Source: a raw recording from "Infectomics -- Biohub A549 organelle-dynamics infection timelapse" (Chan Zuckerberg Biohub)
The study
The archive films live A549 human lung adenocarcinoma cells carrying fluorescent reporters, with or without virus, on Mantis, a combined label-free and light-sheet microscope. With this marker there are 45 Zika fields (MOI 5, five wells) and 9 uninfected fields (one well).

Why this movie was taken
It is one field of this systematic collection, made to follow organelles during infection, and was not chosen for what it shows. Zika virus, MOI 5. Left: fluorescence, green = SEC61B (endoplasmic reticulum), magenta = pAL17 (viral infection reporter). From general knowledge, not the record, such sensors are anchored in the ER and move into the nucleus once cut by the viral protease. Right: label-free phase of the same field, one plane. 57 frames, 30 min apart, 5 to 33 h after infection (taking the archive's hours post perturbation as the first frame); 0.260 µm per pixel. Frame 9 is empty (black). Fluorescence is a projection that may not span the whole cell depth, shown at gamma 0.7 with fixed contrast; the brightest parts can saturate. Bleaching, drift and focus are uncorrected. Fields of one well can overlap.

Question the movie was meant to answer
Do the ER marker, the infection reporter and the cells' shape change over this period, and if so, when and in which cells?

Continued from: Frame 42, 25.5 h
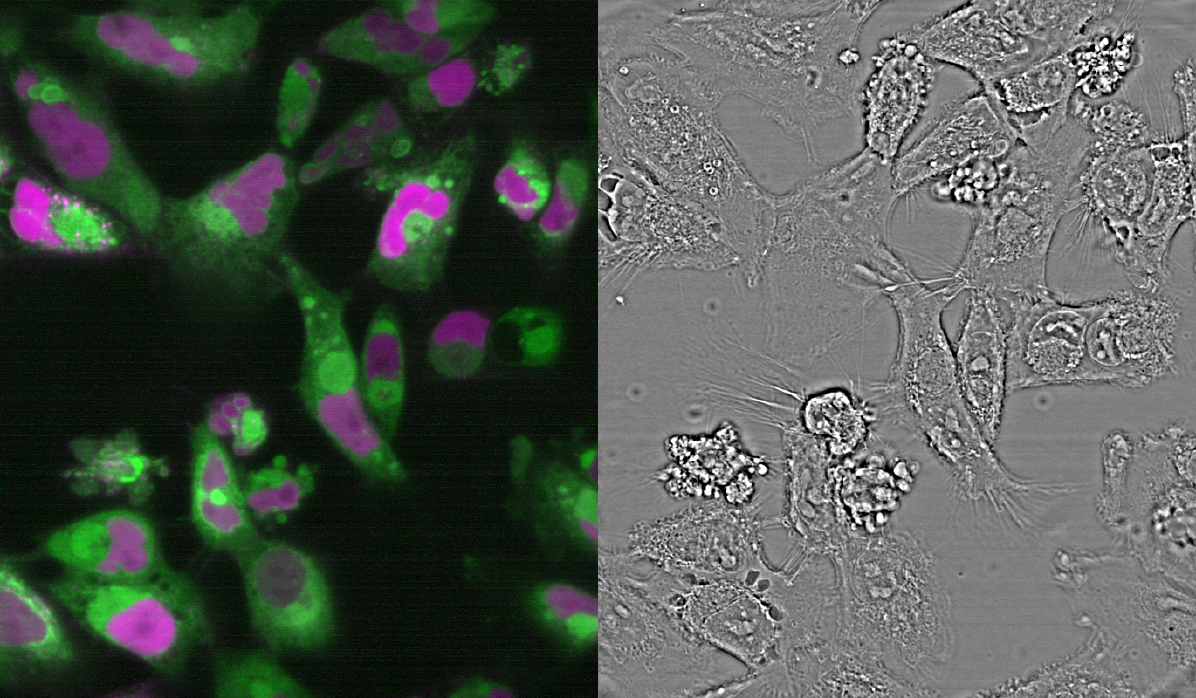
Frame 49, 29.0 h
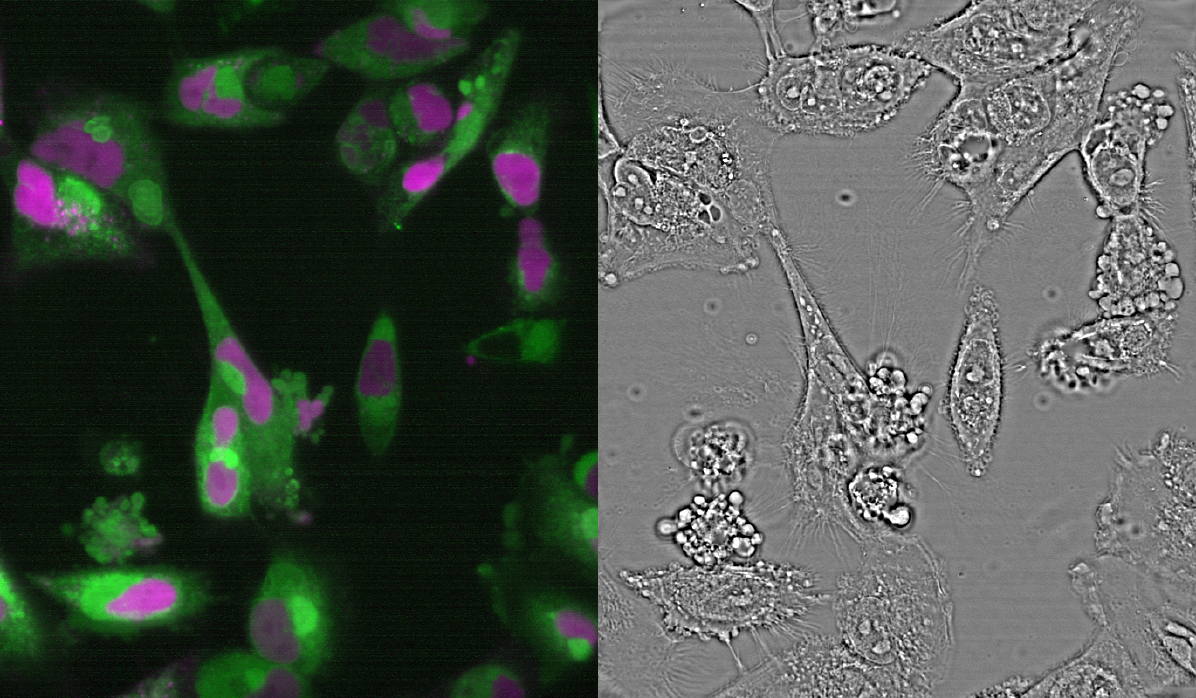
Cell collapse continues, with each cell failing abruptly after hours of stable, ER-laden growth. The long cell with a large round SEC61B body stays spread until 28.5 h; by 29.0 h it is a bleb cluster with pAL17 in small fragments. An upper cell of the lower-left group starts blebbing at 28.5 h and then loses most nuclear pAL17. The pAL17-positive partner of the ER-dense, pAL17-poor cell shrinks and collapses, while that partner persists. This half-hour switch fits apoptosis, probably infection-driven. The lobed-nucleus corpse leaves view by 26.0 h, blurred in phase, so detachment explains some signal loss.

The long-blebbing top cell takes another course. It rounds by 27.0 h against a spread neighbour, and from 27.5 h it lies in a dark ring with the neighbour's SEC61B-filled cytoplasm curving around it, both within one phase outline. The neighbour has probably engulfed or overgrown it; a projection cannot tell full internalisation from overlap.

The laggard below the lower group now remodels: SEC61B gathers into a compact body that notches its formerly oval nucleus from about 26–27 h, after its nuclear pAL17 had begun to rise; that signal is now over three times its 20 h level, supporting delayed infection.

Survivors remain mechanically active. The large gap cell crawls downward, drawing out a long tail. The strongly pAL17-positive cell stretches, and by 28.0 h its curled nucleus becomes compact, leaving a small separate lobe by 29.0 h. Right-edge cells bleb for hours yet retain nuclear pAL17.

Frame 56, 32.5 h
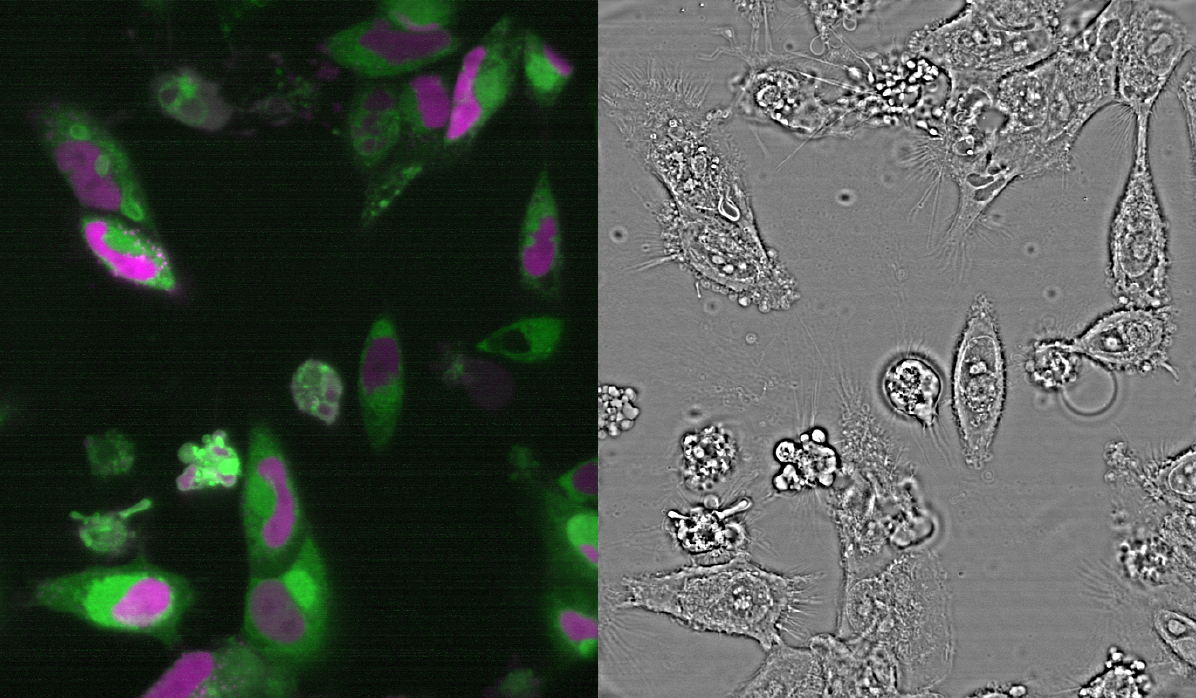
Death continues one cell at a time, and the corpses now change in ways that point to failing membranes. The cell whose two pAL17-positive lobes flank dense SEC61B stretches into a narrow strip by 31.0 h, holds through 31.5 h, then breaks into blebs by 32.0 h, keeping its ER body among scattered pAL17 fragments. Its neighbour, whose nucleus bends around a similar body, stays spread, so an ER body does not fix the moment of death.

In the upper pair, the outer cell collapses by 29.5 h, drawing back off its retraction fibres with pAL17 faint and mixed with SEC61B, probably because the nuclear envelope fails. This leaves the round cell it had surrounded exposed; that cell swells smoothly at 30.5 h and is a cluster of vesicles by 31.0 h, having blebbed on and off since about 18.5 h. Prolonged blebbing can therefore precede death by half a day. Beside the persisting ER-dense, pAL17-poor cell, its dead partner swells a large, smooth balloon faintly filled with pAL17 by 32.0–32.5 h, which would fit secondary necrosis after apoptosis.

Survivors still remodel: the tail across the gap thins and parts, the upper-left cells narrow, and a long-blebbing right-edge cell smooths into a spindle. The solitary spindle cell keeps modest nuclear pAL17 without collapse.

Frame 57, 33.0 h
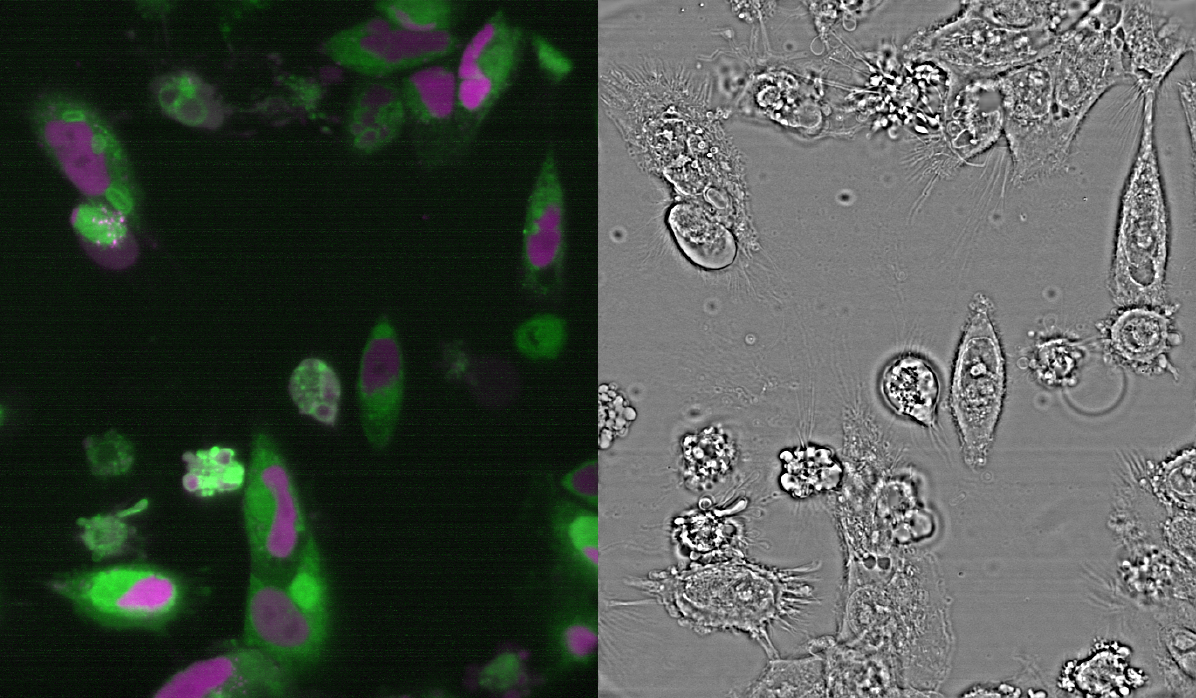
Another infected cell fails within half an hour, this time by ballooning. At 32.5 h the strongly pAL17-positive cell of the upper-left pair is spread, with small blebs only at its lower end; by 33.0 h it has rounded, lost almost all its nuclear pAL17, and swollen a smooth balloon holding faint pAL17. The nuclear envelope probably failed, letting soluble reporter dilute or escape while water entered through a leaky plasma membrane. SEC61B and bright pAL17 puncta stay packed beside the balloon, so the puncta are probably aggregates or membrane-bound. No bleb-cluster stage is visible, so ballooning need not follow apoptosis as I suggested for the earlier corpse; primary lysis is possible, though a brief apoptotic stage could fall between frames.

Its partner stays spread with its rimmed SEC61B bodies. The ER-dense, pAL17-poor cell separates from the earlier corpse and rounds, SEC61B ringing its nucleus; its fate is open. The lower-left cell contracts but keeps nuclear pAL17, and the solitary spindle is unchanged, so outcomes remain unsynchronised at the end.

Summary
Zika depends on the ER to make and process its polyprotein, and pAL17 probably reports the viral protease by sending a fragment into the nucleus. At 5 h some nuclei already held pAL17, but uninfected cells showed the same baseline. From about 8 h pAL17 climbed in two undivided upper nuclei, roughly doubling in one by 11 h, and other cells followed. SEC61B condensed beside nuclei from about 8.5–11 h, and compact bodies were widespread by 15.5 h, although some cells lagged for many hours more. Infected-looking cells still divided, and re-import of cleaved reporter probably refilled daughter nuclei. Early blebbing often reversed. The first likely death came at 20.5–21 h, with more collapses at 24–25.5 h and 28.5–33 h, usually within half an hour after hours of apparent stability. Cells covered nearly two thirds of the field at about 21.5 h but only a third at 33 h, through migration and detachment as well as death, whereas uninfected fields kept filling.

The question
Yes, all three change, cell by cell. Nuclear pAL17 rises from about 8 h in the earliest cells and 9.5–11 h in several lower ones; two upper laggards follow at 20–23 h and one lower cell from about 22 h. ER compaction begins around 8.5–11 h. The order varies: the upper-left nucleus filled by 12 h with its ER still distributed, a lower-left cell condensed its ER before its nucleus clearly filled, and the late lower cell gained nuclear pAL17 before forming an ER body at 26–27 h. Lasting collapse starts near 21 h and affects many, but not all, cells by 33 h. Three uninfected fields from one well showed no sustained nuclear pAL17 rise, and the two examined closely formed no comparable ER bodies; another infected well repeated the reporter and ER changes. This links them to infection, but lobed nuclei, beading and occasional dead cells also occur without virus. The frames at 5, 9.5, 13, 23.5 and 33 h show the sequence well; mitotic mixing, variable reporter expression and cells leaving view blur individual onsets, and no frame shows what kills a given cell.

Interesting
First, an ER body dispersed at mitosis and regathered within about an hour, leaving daughters with split or lobed nuclei (14–15.5 h). Remodelled ER may obstruct segregation or envelope reassembly. Dispersal is clear; obstruction is a guess, since lobed nuclei are common in uninfected cells. Chromosome and lamin imaging, with and without a replication inhibitor, would test it.

Second, the long-blebbing top cell lay within a ring of its neighbour's ER-filled cytoplasm (27.5–29 h), then was exposed when that neighbour collapsed and died itself by 31 h. Living cells may engulf failing infected ones. The surrounding is clear, internalisation is a guess; a membrane dye with fine depth sections would settle it.

Third, collapse took more than one form: bleb clusters with pAL17 fragments (25.5, 32 h), a balloon without a visible bleb-cluster stage (33 h), and smooth swelling before vesicles (30.5–31 h). These may be apoptosis and lysis, with moderate confidence. Minute-scale imaging with caspase and membrane-permeability dyes, plus caspase inhibition, would distinguish separate pathways from successive stages.

